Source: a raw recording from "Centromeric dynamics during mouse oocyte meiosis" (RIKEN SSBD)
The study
The collection holds confocal time-lapses of mouse oocytes in meiosis, on SUMO, PIAS ligases, Sgo2 and PP2A at centromeres, and on centromeric cohesion.

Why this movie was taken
It is one of a set of oocytes expressing tagged SUMO2 or SUMO3, in a conjugatable (gg) form or, for comparison, a non-conjugatable (ga) form. Going by the folder name, this oocyte has conjugatable SUMO3, which can be attached to other proteins; the signal alone does not separate attached from free SUMO. Green is the tagged SUMO3; magenta is not named for this set and is probably H2B-mCherry, marking chromosomes. No treatment is stated. It is a single view with 15 frames, about 9.41 min apart, from 0 to 131.7 min, and is one of two recordings of the session, probably consecutive parts. The meiotic stage at the first frame is not recorded. Each frame is a maximum projection of 10 planes 2.7 µm apart, so objects at different depths can overlap. The field is 30 µm (0.085 µm per pixel). Frames are smoothed, with gamma 0.8 and one fixed contrast per channel; bleaching is uncorrected. Whole-field jumps are probably the microscope re-centring.

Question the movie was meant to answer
Where is tagged SUMO3 relative to the chromosomes, and do its location and level change during the recording?

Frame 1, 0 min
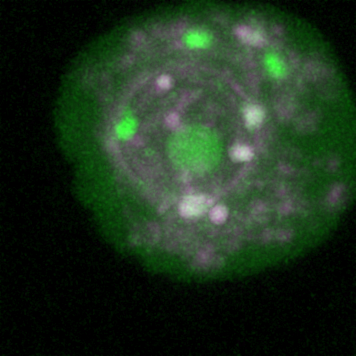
A mouse oocyte waits in prophase I inside a large nucleus, the germinal vesicle. There, cAMP signalling normally keeps CDK1 inactive; once this brake is lifted, the nuclear envelope breaks down and bivalents condense for meiosis I. SUMO3 is a small protein that ligases such as PIAS attach to chromatin and nuclear-body proteins, and proteases remove it. The experiment asks where SUMO3 sits relative to chromatin and whether that changes, perhaps through meiotic resumption.

The oocyte is still at the germinal vesicle stage: the SUMO3-filled body is about 25 µm across, right for this nucleus and far too small for a whole oocyte, and its sharp border with the much dimmer cytoplasm suggests an intact envelope. Chromatin (probable H2B) forms a ring about 13 µm wide, probably surrounding the nucleolus, as in the transcriptionally quiet "surrounded nucleolus" state of full-grown oocytes, though fainter chromatin also spreads outside it. Compact chromatin masses on and near the ring, probably chromocentres of pericentromeric heterochromatin, carry SUMO3 to differing degrees. Three intense SUMO3 bodies contain little H2B, so they are probably nuclear bodies. A smooth SUMO3-rich sphere about 4.5 µm wide appears within the ring; the projection cannot show whether it lies inside the nucleolus or above it.

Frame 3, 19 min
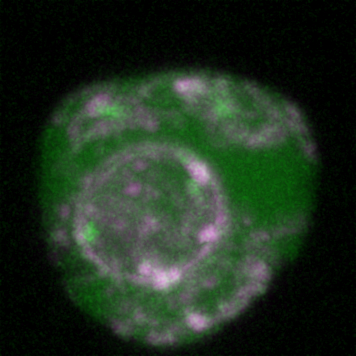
The oocyte is probably preparing for nuclear envelope breakdown: its chromatin is condensing while the envelope still holds. By 19 min the diffuse H2B haze has gathered into thick strands, many against the nuclear border, leaving chromatin-free nucleoplasm between them. The perinucleolar ring keeps its roughly 13 µm width but sharpens. Rising CDK1 activity probably drives this, but it is not measured here.

The SUMO3 bodies stay bright at 9 min, then dim sharply and blur by 19 min. Over the same interval SUMO3 in chromatin-poor nucleoplasm rises by about 30% and stays confined by a sharp border, so bleaching or leakage cannot easily explain the loss. The bodies are probably disassembling into the soluble pool, perhaps through deSUMOylation. They need not be PML bodies: mouse oocytes are reported to lack these, and endogenous SUMO is found instead in nucleoplasm, nucleolus and pericentromeric heterochromatin (PMC9194678). Chromocentres also carry about a fifth less SUMO3 relative to H2B, partly perhaps because compaction concentrates H2B.

The SUMO3-rich sphere had already gone by 9 min, before the bodies dimmed; it either dissolved or left the imaged depth.

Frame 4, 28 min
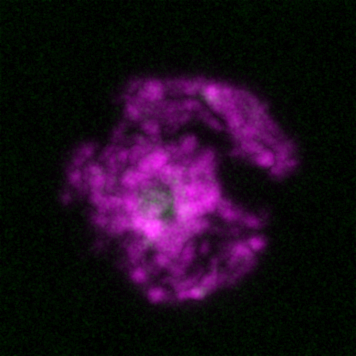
The oocyte has undergone germinal vesicle breakdown, committing it to meiosis I. Within one 9 min interval, the nucleoplasmic SUMO3 and its sharp border both vanish, while H2B stays bright on the chromatin. The cytoplasm around the chromatin gains faint SUMO3 at the same time, roughly 1/25 of the former nucleoplasmic level. That is close to the 30-fold or so dilution expected when a soluble pool escapes through a permeable envelope into an oocyte typically about 75-80 µm wide. Most SUMO3 was therefore free or on mobile proteins, though deSUMOylation could have added to the release.

The perinucleolar ring has collapsed into a crowded chromatin mass, probably because the nucleolus is disassembling and no longer holds chromatin at its surface. Brighter H2B and a chromatin territory shrunk from about 23 to 20 µm indicate further compaction, but individual bivalents are not yet resolved.

The three SUMO3 bodies are no longer distinct, but not all SUMO3 has left. A central patch about 4.5 µm wide at half its peak, possibly a nucleolar remnant, sits in a chromatin-poorer spot, a weaker SUMO3 signal follows the chromatin itself, and two small peripheral chromatin spots stand out. Whether the spots are centromeric cannot be told without a centromere marker.

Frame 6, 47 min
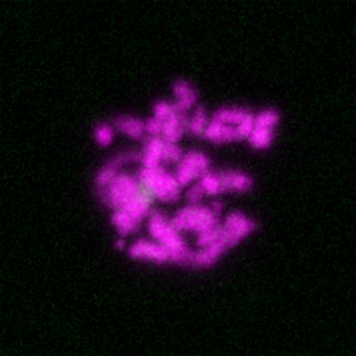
The oocyte is resolving its chromatin into individual meiosis I chromosomes. At 38 min the chromatin is still thick, blurred masses, but by 47 min several separate, smooth-edged bodies about 1.5-2 µm thick stand out. One peripheral body has a narrow central gap, as expected for a ring bivalent held by two crossovers, although overlapping chromosomes could look the same. Condensin-driven compaction under high CDK1 activity is the likely cause. The chromatin territory also shrinks from about 20 to 16 µm, with much of that by 38 min. Microtubules growing around the chromosomes may help gather them, but are unlabelled; no spindle-like alignment is evident yet.

The central SUMO3 patch contracts from about 4.5 to 2 µm while its peak brightness holds, so it loses its dim outer part but its core stays dense. This fits a nucleolar remnant that contracts as it sheds SUMO3 more than one that simply dissolves, and the steady core argues against strong bleaching.

A weak SUMO3 signal still covers the condensing chromosomes and follows their outlines. Its mean level barely changes as chromatin compacts, but relative to H2B it falls by about a fifth. This pool survived envelope breakdown, so it is chromatin-bound, either conjugated or held non-covalently. It is spread along the chromosomes, with no centromere-like pattern.

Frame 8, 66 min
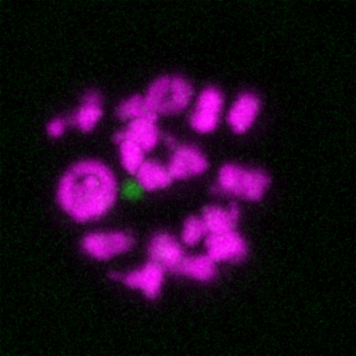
The oocyte has entered a prometaphase I-like phase in which its bivalents separate and spread outward. The chromosome territory reverses its shrinkage, widening from about 16 to 19 µm, as tangled bodies become short, thick bivalents with clear gaps between them. In other mouse oocytes a microtubule ball forms around the chromatin after envelope breakdown (PMC5797964); its growth probably pushes the chromosomes apart and opens the interior here, although microtubules are unlabelled. Further compaction and a chromosome-surface coat that keeps neighbours apart could contribute. A round H2B mass about 5 µm wide may be a ring bivalent overlapped by another at a different depth, or several clustered chromosomes.

SUMO3 persists as one compact body beside this mass, clear of chromatin. It has narrowed from about 2 to under 1.5 µm at half its peak, and its peak is roughly a quarter to a third brighter while its total signal is about unchanged, so it is condensing rather than gaining SUMO3. It may be a nuclear-body or nucleolar remnant.

The chromosomes still carry a weak, even SUMO3 signal, but relative to H2B it has fallen by nearly half since 47 min. As the compact body brightened meanwhile, bleaching is an unlikely cause; deSUMOylation or release of SUMO3-bearing proteins from chromatin is more probable.

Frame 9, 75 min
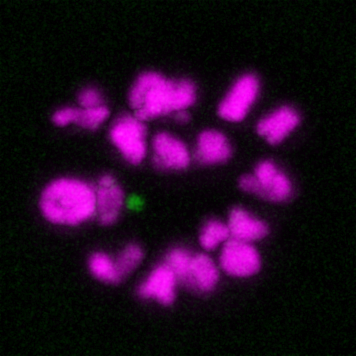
The oocyte keeps driving its bivalents apart and outward, so the interior of the chromosome territory empties. The territory widens from about 19 to 22 µm along one axis but barely along the other. The chained central bivalents separate into discrete short, thick bodies, and most chromatin now lies around a clear space. A growing microtubule mass would probably push chromosomes this way, as in other mouse oocytes. The uneven widening could hint at an early spindle axis, but the projection hides depth and the bivalents share no common orientation. The round H2B mass resolves into a bright oval and a dimmer neighbouring body, favouring overlapped chromosomes over a single 5 µm ring bivalent.

The SUMO3 body persists with an unchanged peak but is slightly narrower, so its total signal is about a fifth lower. Bivalents beside it have moved away while it shifted little, so it is probably not tethered to them.

Over the same 9 min the faint SUMO3 on the chromosomes drops by about a third, to some 30% of its 28 min level relative to H2B. The steady peak of the body makes bleaching a poor explanation, so the chromosomes are probably losing SUMO3 or the proteins that carry it. What remains is spread over the bivalents, with no clear centromeric foci.

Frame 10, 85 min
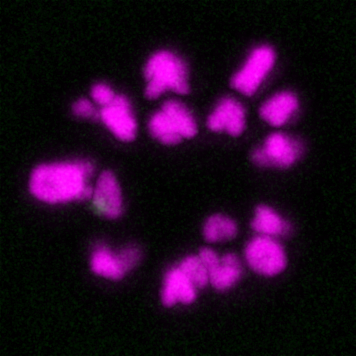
The oocyte keeps moving its bivalents outward, leaving an increasingly open ring around a chromatin-free centre. The chromosome territory now grows mainly along the axis that lagged before, from about 20 to 22 µm, against 22 to 23 µm along the other. This near-round outline weakens my hint of an early spindle axis. The largest chromosome-free circle inside the ring widens from about 6.5 to 8 µm as bivalents on one side move away from it. An expanding microtubule mass remains the probable driver. The ring could be an early form of the "prometaphase belt" known from other mouse oocytes, but depth is lost here. Several bivalents show notched or two-lobed outlines, which could reflect arms joined at crossovers, or overlap.

The SUMO3 body has apparently shifted about 3 µm, from the interior side of a dim bivalent to overlap its outer edge, while that bivalent barely moved. Its peak nearly halves and its total signal falls by about 40%, through loss of SUMO3, a move out of the imaged planes, or both. It is probably an untethered remnant passing above or below; new SUMO3 loading on this chromosome is less likely but not excluded. The diffuse SUMO3 on the bivalents keeps fading, to about a fifth of its 28 min level relative to H2B.

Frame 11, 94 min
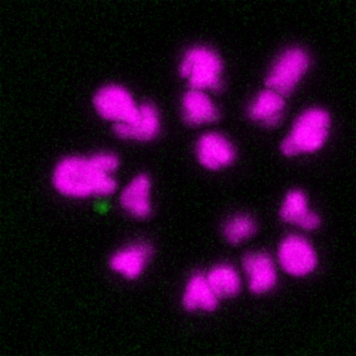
The oocyte has stopped pushing its chromosomes outward and is rearranging them within a territory of nearly constant size (about 23 by 22 µm). Allowing for a shared shift of roughly 2.5 µm, most bivalents keep their places. However, a broad body on one flank is apparently replaced by two, one about 2.5 µm further into the clear interior, while two bodies nearby now overlap. The interior one may have been uncovered from another depth or moved by microtubules, so the open ring does not yet look like a settled prometaphase belt. About 17 bodies can be counted, close to the mouse's 20 bivalents if a few overlap, suggesting homologues are still paired. None are aligned as on a metaphase plate.

The SUMO3 body, now about 1 µm wide at half its peak, lies clear of the dim bivalent, between it and a large two-pronged body. This argues against SUMO3 loading on that chromosome at 85 min and favours a mobile, untethered remnant. Its peak recovers while its total signal stays the same, so part of its dimness at 85 min was probably blur from lying between planes; the earlier loss of total signal is not recovered. Only a trace of diffuse SUMO3 remains on the chromosomes, about a seventh of the 28 min level relative to H2B.

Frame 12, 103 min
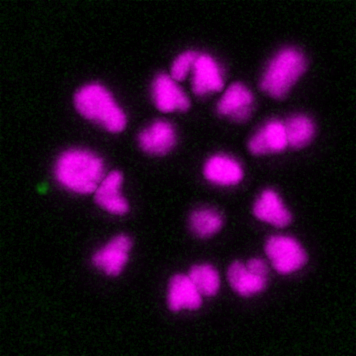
The oocyte is still shuffling its bivalents individually rather than congressing them to a plate. The territory stays about 22 µm across, but after allowing for a shared drift of roughly 1.5 µm, neighbours move about 1.5-3 µm in different directions. One bivalent apparently separates from its overlapping partner and moves inward, while the dim one also shifts toward the centre. The open ring is therefore partly filling in, which weakens my prometaphase belt idea. Microtubules sliding bivalents over a rounded, unlabelled spindle mass would fit, since bivalents above or below it would project into the middle. The two-pronged body now looks round, probably because it has turned. About 18-19 bodies are distinguishable, still consistent with 20 paired homologues.

The SUMO3 body moves about 4 µm relative to the chromosomes, ending outside the outermost bivalent. It is smaller, under 1 µm wide at half its peak, and its total signal drops by about a third, continuing a loss seen since 75 min; progressive dissolution is now more likely than a stable body, though bleaching or depth could contribute. Its exit supports an untethered remnant, probably carried by cytoplasmic or microtubule-driven movement. Diffuse SUMO3 on the chromosomes is down to about a tenth of its 28 min level relative to H2B.

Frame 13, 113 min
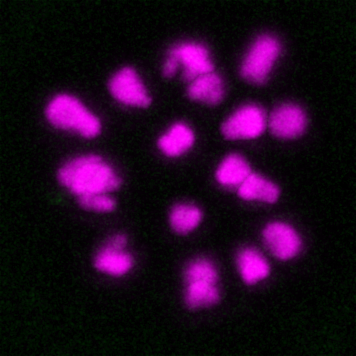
The oocyte is still moving its bivalents one by one over a territory of nearly constant size (about 22 by 23 µm), with no common axis and no metaphase plate. After allowing for a shared drift of about 0.5-1 µm, one bivalent moves outward while its inner neighbour moves inward, widening their separation from about 4 to 6 µm. Elsewhere a pair closes from about 5 to 2.5 µm and now touches in projection. Such opposed movements argue against simple rotation of the whole group and fit microtubule- and motor-driven sliding, though microtubules are unlabelled. A two-lobed bivalent now looks compact and a blurred inner one sharper and notched, probably because they have tilted or changed depth. No homologue separation is evident.

The SUMO3 body has almost vanished, leaving a faint spot near its last position with about a third of its previous signal. This continues its decline since 75 min, so dissolution is the likely reading, although a body this small could also lie between the widely spaced planes. Chromosomes show no compensating gain; their residual SUMO3 is slightly lower than before.

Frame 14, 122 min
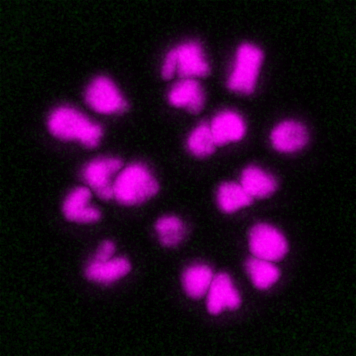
The oocyte is still reshuffling its paired homologues in prometaphase I, mostly by local sliding and turning. The territory stays about 22-23 µm across, and no plate or shared axis forms. One touching pair parts from about 3.5 to 5 µm between centres, while another pair closes from about 5.5 to 3.5 µm. A third pair stays in contact but its axis turns steeply, probably as microtubules and motors push the two independently. The central bivalent has probably shifted about 2 µm to join a neighbour, though identities are uncertain there.

A broad mass and a two-lobed body each resolve into two, so both were probably overlapping bivalents. About 19 bodies are now distinguishable, close to 20 bivalents, so the touching pairs are more likely separate bivalents than separating homologues. Several show V-shaped or notched outlines, as expected of arms joined by a crossover.

The last SUMO3 spot is gone. A second frame without the body favours dissolution or exit from the imaged volume over a gap between planes. The diffuse chromosomal SUMO3 has faded almost to background, less than a tenth of its 28 min level relative to H2B, and no centromere-like foci replace it.

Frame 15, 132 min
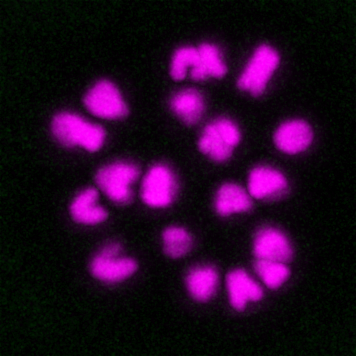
The oocyte ends the recording in prometaphase I, with its bivalents now more individually spaced but still no metaphase plate. After allowing for a shared drift of about 0.5 µm, several touching neighbours part: centre distances grow from about 2.4 to 3.3-3.5 µm in two pairs, and an overlapping peripheral pair opens side by side. The central pair instead overlaps more. The territory stays about 22-23 µm across, so this is local redistribution, probably by microtubules and motors, rather than expansion.

I can now distinguish about 20 bodies, refining my count of 19 and matching the mouse's 20 bivalents. U- and V-shaped outlines also fit homologues still joined by crossovers. In other mouse oocytes meiosis I takes about 8-12 h and the spindle needs about 4 h to become bipolar (PMC5797964), so pairing without a plate is expected here.

Chromosomal SUMO3 is now indistinguishable from the trace that spill-over from H2B could give, and the compact body has not returned. Antibody staining in other mouse oocytes finds SUMO2/3 on chromosomes in prometaphase and metaphase I (PMC11496499), so a small conjugated pool below detection here remains possible.

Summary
The oocyte leaves prophase arrest and reaches prometaphase I. At 0 min, its intact germinal vesicle holds soluble SUMO3, three bright SUMO3 bodies, a SUMO3-rich sphere and SUMO3-bearing chromocentres. The sphere is gone by 9 min. By 19 min, chromatin (probable H2B) condenses and the bodies dim, probably as CDK1 activity rises. The envelope breaks down between 19 and 28 min: nucleoplasmic SUMO3 and its border vanish and the cytoplasm gains faint SUMO3, as expected from dilution into the much larger cell.

The perinucleolar ring collapses, and chromatin gathers into a territory about 16 µm wide by 47 min while bivalents begin to resolve. From 66 to 85 min they spread to about 22 µm and open a central space, probably pushed by unlabelled microtubules. They then move individually and partly refill that space. At 132 min, about 20 bodies fit 20 paired homologues; no metaphase plate or anaphase appears. After envelope breakdown SUMO3 persists in two places: a weak coat on all chromosomes, which fades steadily, and a central patch that contracts into one compact body, shrinks from 75 min and is gone by 122 min.

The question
The movie largely answers it. At 0 min SUMO3 fills the nucleus, concentrates in nuclear bodies and overlaps chromocentres. Most leaves between 19 and 28 min. A weak signal then follows the chromosomes; relative to H2B it drops to about 45% of its 28 min level by 66 min, 20% by 85 min and under 10% by 122 min, ending at the level H2B spill-over could give. It is spread along the bivalents, with no clear centromeric foci, and no centromere is marked.

In the one oocyte with non-conjugatable SUMO3 examined, the chromosomal signal relative to H2B falls about sevenfold within 19 min of its first frame after breakdown; here it falls by only a fifth. Two other conjugatable SUMO3 oocytes also retain it longer. Part of the lasting signal is therefore probably conjugated, but one control oocyte cannot settle this.

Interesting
1. The SUMO3 bodies dim by 19 min, while nucleoplasmic SUMO3 rises and is still confined, so their disassembly may precede envelope breakdown, perhaps through deSUMOylation. A second conjugatable SUMO3 oocyte shows the same order, so I am confident of it, but not of the mechanism. Mouse oocytes are reported to lack PML bodies (PMC9194678), so their identity is open. Faster imaging, body markers and SENP inhibition would test it.

2. Chromosomal SUMO3 fades over more than an hour while bivalents individualise. From 47 to 75 min the nearby SUMO3 body keeps or gains peak brightness, so bleaching is an unlikely cause. Gradual deSUMOylation or release of modified proteins could explain it. I am sure of the decline, not the cause; more ga oocytes and SENP inhibition would help.

3. One SUMO3 body outlasts the nucleus by over an hour, moves outside the bivalents and disappears. Similar bodies persist in two other conjugatable SUMO3 oocytes, but the patch in the ga oocyte is gone within about 20 min, so it may need SUMO conjugation. It could be a nucleolar remnant or another condensate. Nucleolar markers and finer z-steps would help.

4. Chromocentres differ in SUMO3 at 0 min: relative to H2B and above the nucleoplasm, the brightest vary about two- to threefold. Pericentromeric domains may be SUMOylated unequally, or overlap may mislead. Single planes and centromere labelling could distinguish these.

